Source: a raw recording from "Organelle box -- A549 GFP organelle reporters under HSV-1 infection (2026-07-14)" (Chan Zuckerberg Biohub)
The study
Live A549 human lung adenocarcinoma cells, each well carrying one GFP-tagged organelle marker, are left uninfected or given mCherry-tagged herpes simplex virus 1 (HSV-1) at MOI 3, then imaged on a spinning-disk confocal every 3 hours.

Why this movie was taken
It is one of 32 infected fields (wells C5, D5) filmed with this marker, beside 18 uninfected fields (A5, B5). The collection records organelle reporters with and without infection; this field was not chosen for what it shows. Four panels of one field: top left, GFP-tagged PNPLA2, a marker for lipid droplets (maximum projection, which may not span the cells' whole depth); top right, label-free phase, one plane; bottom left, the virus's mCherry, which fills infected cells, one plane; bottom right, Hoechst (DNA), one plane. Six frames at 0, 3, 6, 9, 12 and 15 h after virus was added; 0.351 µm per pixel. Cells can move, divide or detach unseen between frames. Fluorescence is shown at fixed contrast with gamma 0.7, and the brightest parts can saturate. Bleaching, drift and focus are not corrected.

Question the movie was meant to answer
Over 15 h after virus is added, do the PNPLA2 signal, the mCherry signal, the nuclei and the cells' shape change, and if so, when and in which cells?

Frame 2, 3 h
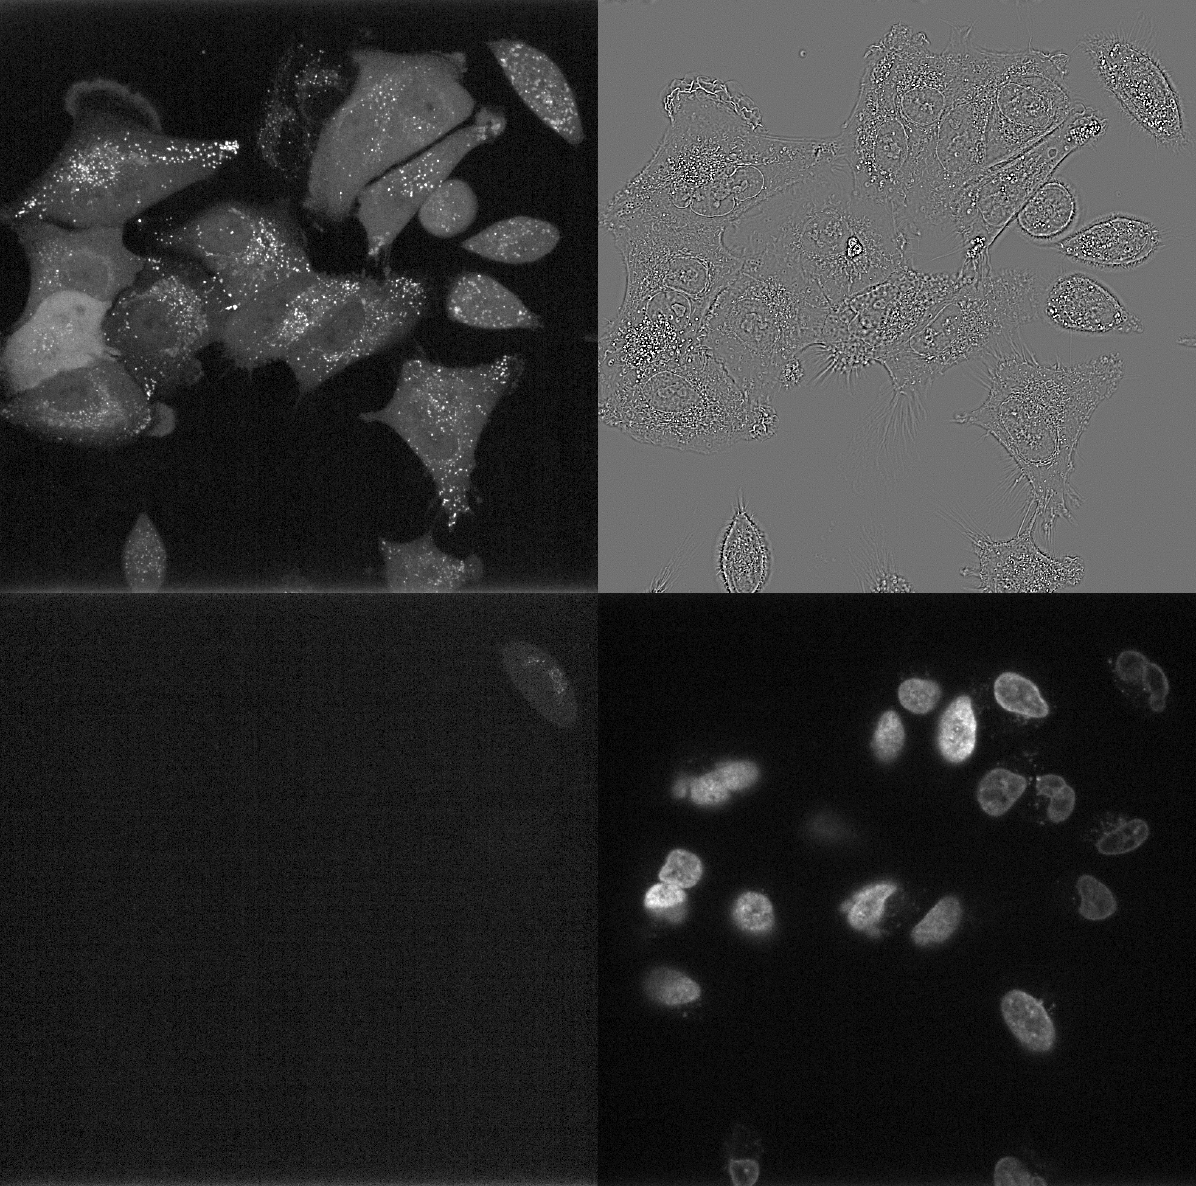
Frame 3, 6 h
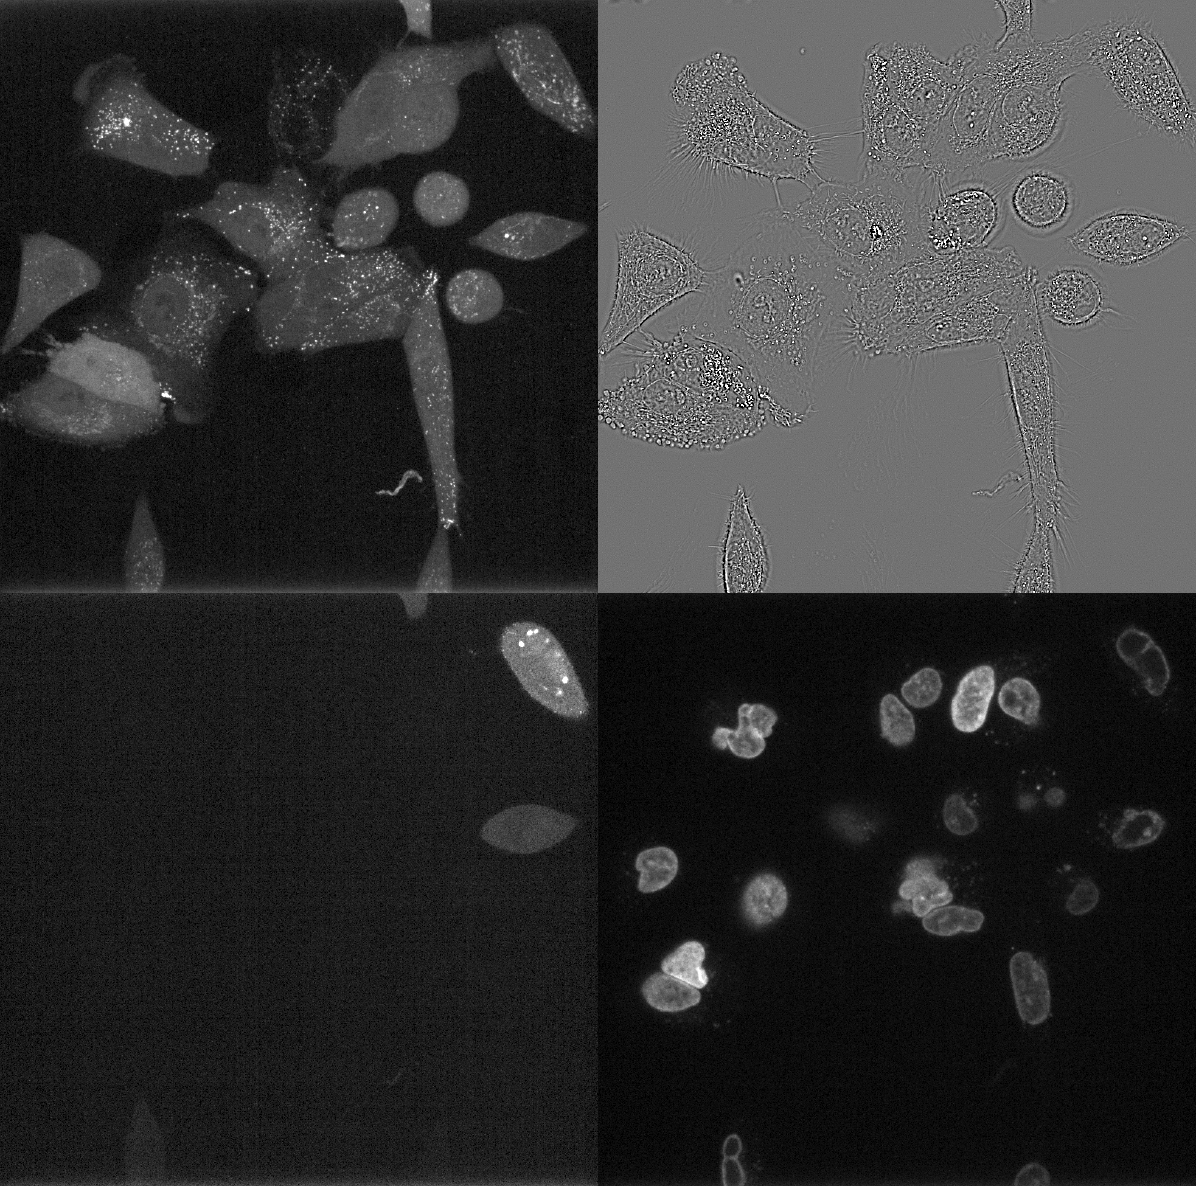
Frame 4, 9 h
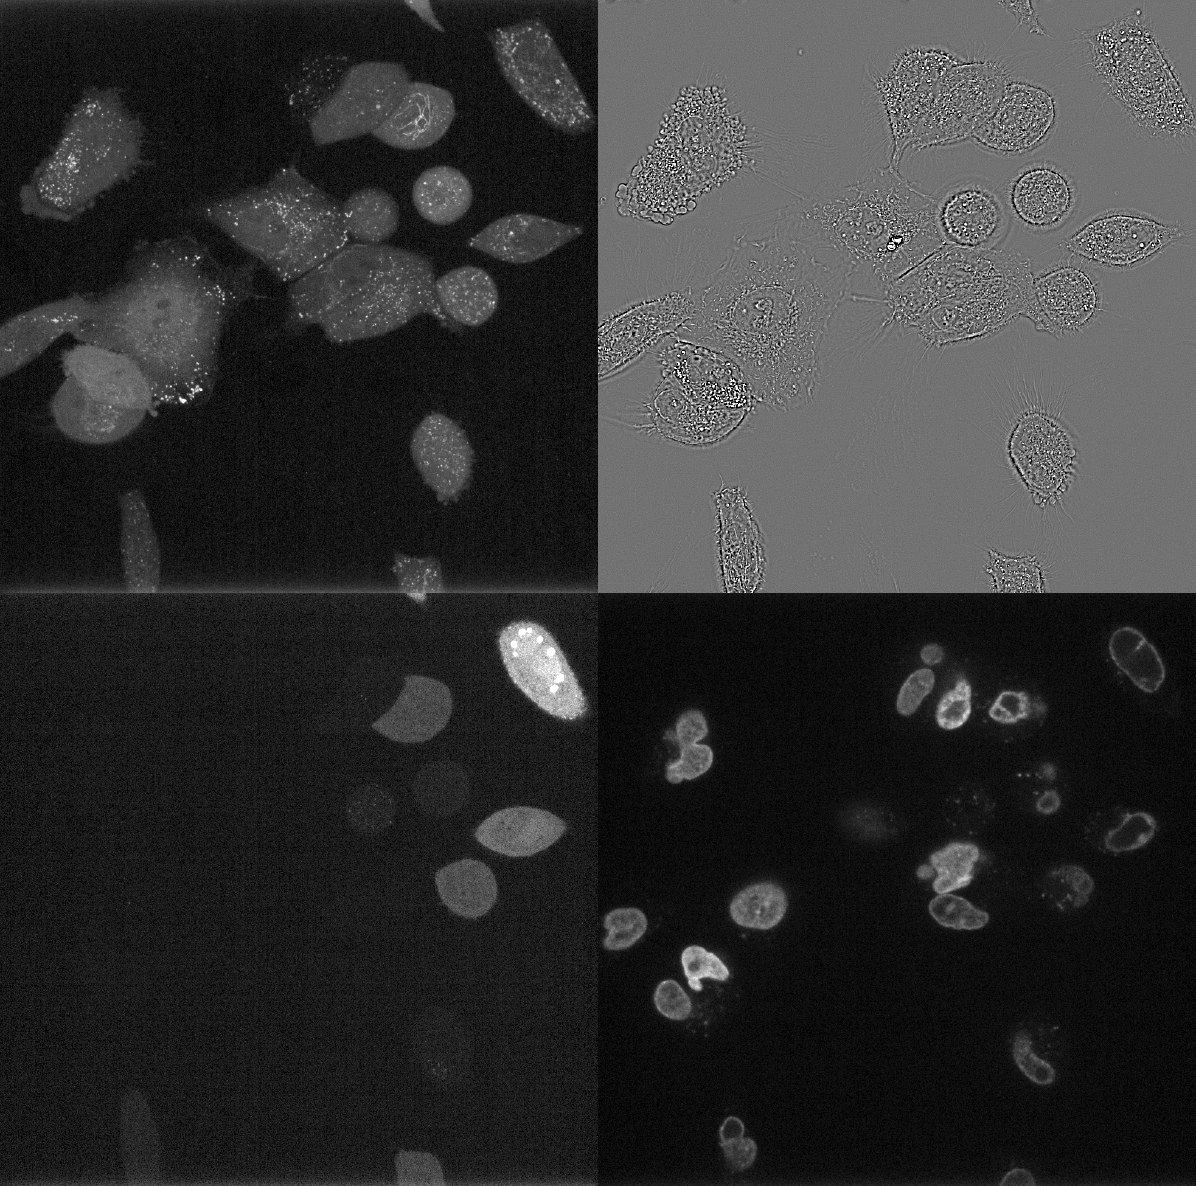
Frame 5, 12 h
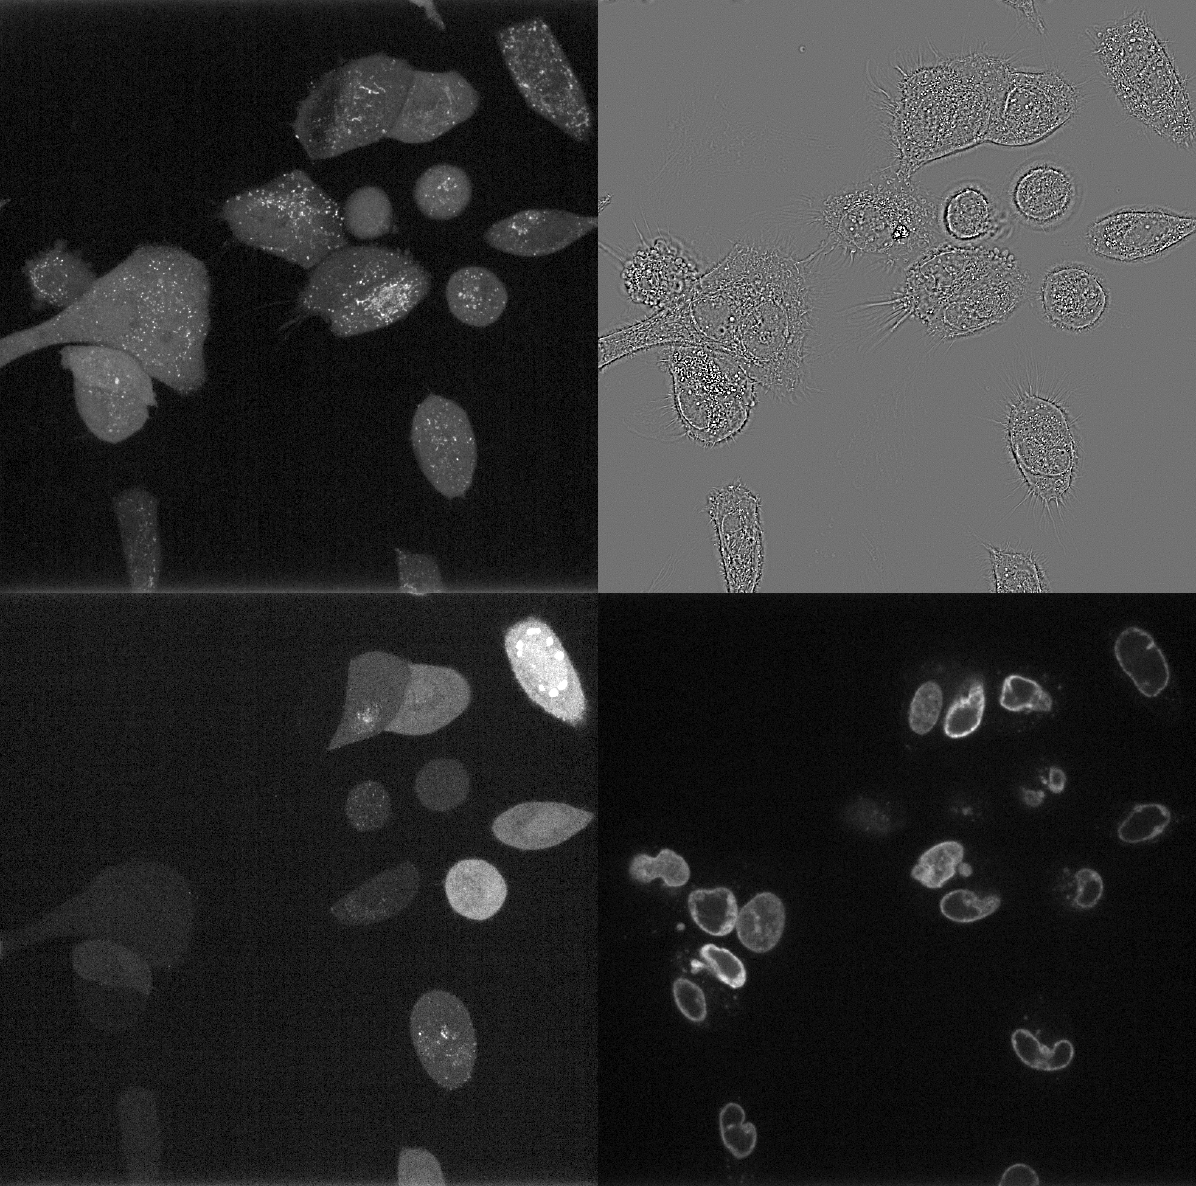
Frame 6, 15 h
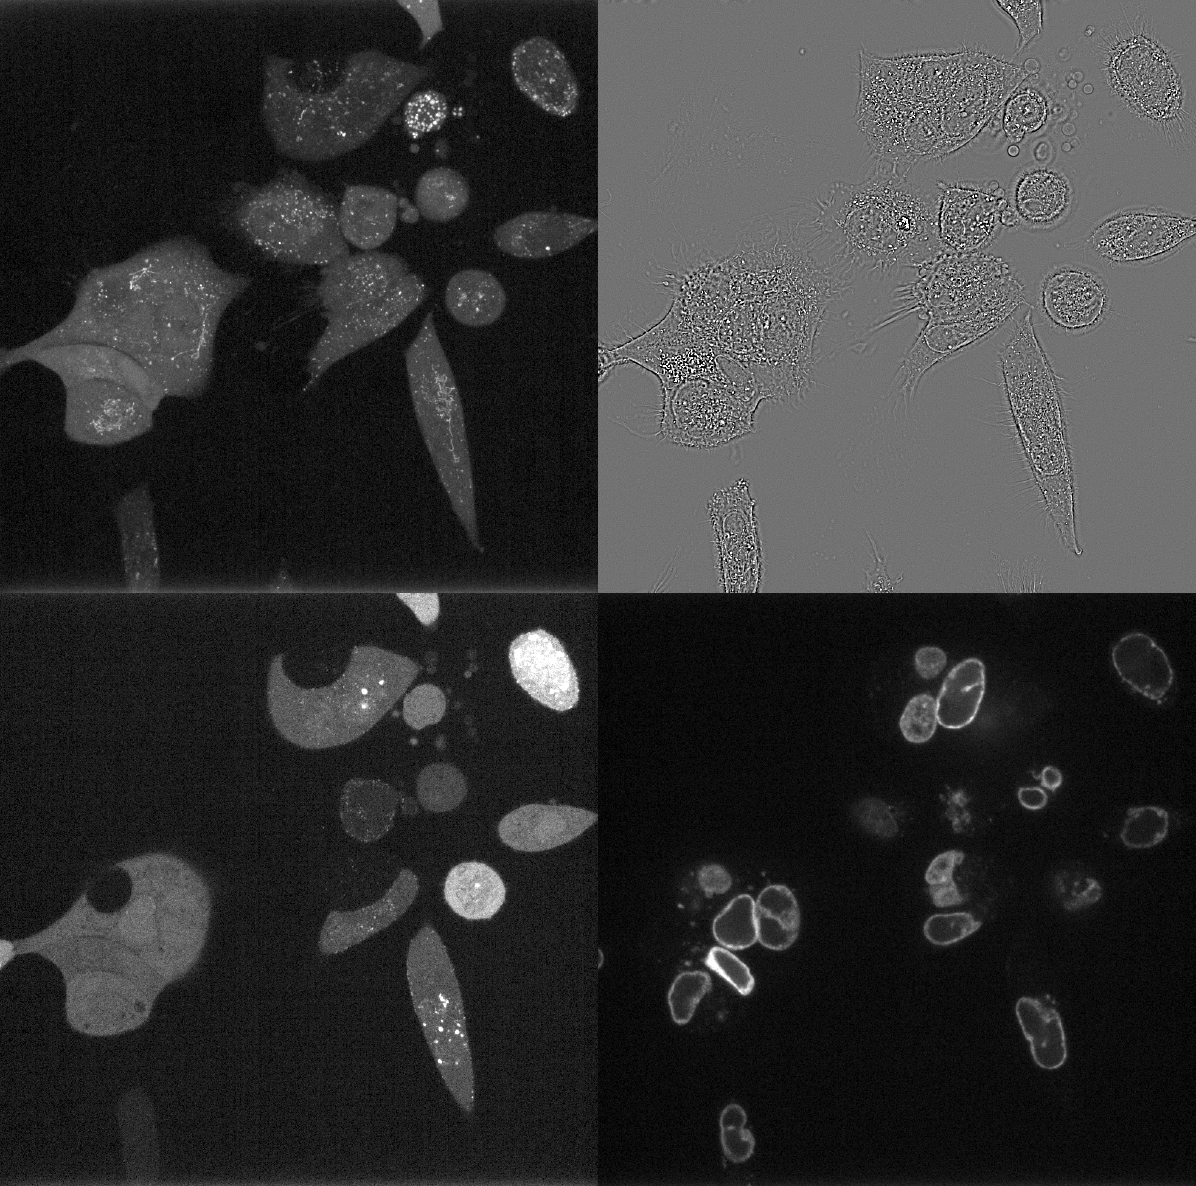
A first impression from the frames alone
MCherry-negative cell contracts, moves to infected neighbours and ends in a round pocket inside their outline. Seen: the large upper-left cell shrinks and blebs by 9 h without clear mCherry, lies beside the left group at 12 h, and at 15 h a small compact nucleus sits where mCherry is excluded as a rounded hole. Its nucleus was lobed earlier. Inference: it may be entosis-like invasion, engulfment of a dying bystander, or wrapping by a spreading syncytium. A bystander or abortively infected cell taken into infected cells would be an unexpected fate.

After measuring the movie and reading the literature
Shrunken virus-negative cell nests in infected neighbours' side
In one field of herpes-infected lung cells, a shrinking, blebbing cell with no visible virus signal probably moves to an infected group and is last seen in a round bay in the infected cells' edge, about three-fifths surrounded but open on one side, so swallowing is not shown.

Engulfment is not shown: the needed test, a z-stack or membrane label, cannot be run on this movie, and the contour speaks against enclosure. Of 24 mCherry-low nuclei counted at 15 h in four infected movies, none is shown enclosed and one lies in a deep bay.

That one is the event reported. A flat cell at the upper left contracts from about 1,150 µm² at 6-9 h to about 480 µm² at 12 h, is covered in blebs, and its mCherry stays at background. By 12 h a blebbing cell with a lobed nucleus touches the left-hand group. The 9-12 h step is about 43 µm across a 3 h gap, so identity is likely, not proven.

At 15 h that cell has left its place, and a sharp round gap, 17-20 µm across, appears in the group's mCherry, holding a small filled nucleus of 110 µm². mCherry there is about 6% of host. At 12 h the same pixels read as infected cytoplasm, with negligible drift in GFP. Infected cytoplasm has been displaced in this plane. Whether the cell pushed in or the group spread is open, because the host nuclei moved too.

The pocket is a bay: infected cytoplasm lies in 15 of 24 directions and the remaining 135° opens outward. The hole is in single-plane channels, so projection did not create it, but one plane cannot show a roof or floor. GFP, a maximum projection, remains at 80% of host and decides nothing.

Shallower versions occur elsewhere: a second bay in this field, a compact-nucleus cell in D5_0, and round mCherry-low cells denting neighbours in C5_1. None of three other infected movies has an equally deep one, which counts against calling this purely ordinary contact. A second high score, in D5_0, proved false. Uninfected wells cannot be tested the same way, so a role of infection is untested.

Best explanation: a shrunken cell nesting against flat infected neighbours (about 70%, inference). Incomplete entosis remains possible: craters precede covering in attached carcinoma cells (PMC5624876). Lack of mCherry need not mean uninfected; many HSV-1-exposed fibroblasts stay ICP4-negative and are argued to be abortively infected (PMC6570482).

The record has no paper, and searches found no matching report, which is weak evidence of absence. The archive's 3D GFP and phase stacks could show whether the bay is roofed over.

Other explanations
(a) Early or incomplete entosis or engulfment, caught before closure. Needed test: a z-stack or membrane label; cannot be run here. For: contraction and blebbing beforehand, deepest bay of 24, compact nucleus; a crater precedes covering in entosis (PMC5624876). Against: open contour, 0 of 24 enclosed, movie ends at 15 h. About 15%.
(b) Infected cytoplasm or a syncytium spreading round a passive dying cell. For: two nuclei share an apparently continuous mCherry area at 12-15 h. Against or unresolved: host nuclei themselves shifted right by about 16-22 px, so who moved cannot be separated; no membrane label to prove fusion. About 10%.
(c) A vacuole, or another cell arrived unseen. For: 3 h gaps, one of two lobes seen. Against: a nucleus lies in the hole and the 12 h cell is gone from its place. About 5%.
Projection and drift: the mCherry and Hoechst hole is in single planes, so projection did not make it, but a single plane can make a cell lying in a dent, on top, or beneath look alike. GFP is a maximum projection and stays at 80% of host there, which fits either the cell's own GFP or host above or below. Registration shift is at most 0.2 px in GFP, frames 4-6 (Hoechst registration gave 3-11 px, attributed to moving nuclei).

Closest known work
Nearest opened: PMC5624876, entosis in attached A431 and MCF7 cells. The invader deforms its neighbour, a cavity and deep crater form, then a flat protrusion covers it. Same: round compact cell in a crater of a flat neighbour. Differs: no virus; enclosure shown by scanning EM. Left as new: only that one mCherry-negative cell in an HSV-1-exposed culture reaches a crater-like, open stage.
PMC6570482 (opened): time-lapse of HSV-1 in fibroblasts at MOI 2; about half become ICP4-positive and negative cells are argued to be abortively infected. Differs: nothing on wrapping in the passages read.
PMC6249643 (opened): HSV-1-GFP effects on HeLa shape from 8-10 h, surface roughening at 16 h. Differs: no engulfment in the passages read.
PMC5425256 (abstract only): vaccinia F11, ROCK-dependent contraction; contraction and blebbing common in viral infections.
PMC10675736, PMC13556964 (abstracts only): HSV-1 syncytia; fusion, not nesting.
Searches for virus cell-in-cell and A549 entosis gave no matching report.

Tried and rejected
A first hole segmentation leaked into the background, which itself showed that the pocket joins the outside; its hole numbers were discarded. A largest-inscribed-circle fit slid to the open side; rays from the true centre replaced it. Whole-cell GFP masks at 0, 3 and 12 h merged with neighbours; only the separable 6 and 9 h and hand-cut 12 h areas are used. An automatic pit detector found both main-movie bays (0.71-0.75 and 0.50-0.58), but its 0.88 scores in C5_1 are 34-36 µm gaps between cells without GFP, and it missed shallow notches, so it gives no rate. The nucleus-based count flagged one other 15/24 case, in D5_0 at x 48, y 488; on inspection it is blurred Hoechst at the edge of a cell-free gap. It also flags round cells merely lying between infected ones (C5_1 at x 73, y 156, 12/24), so its scores overstate nesting.

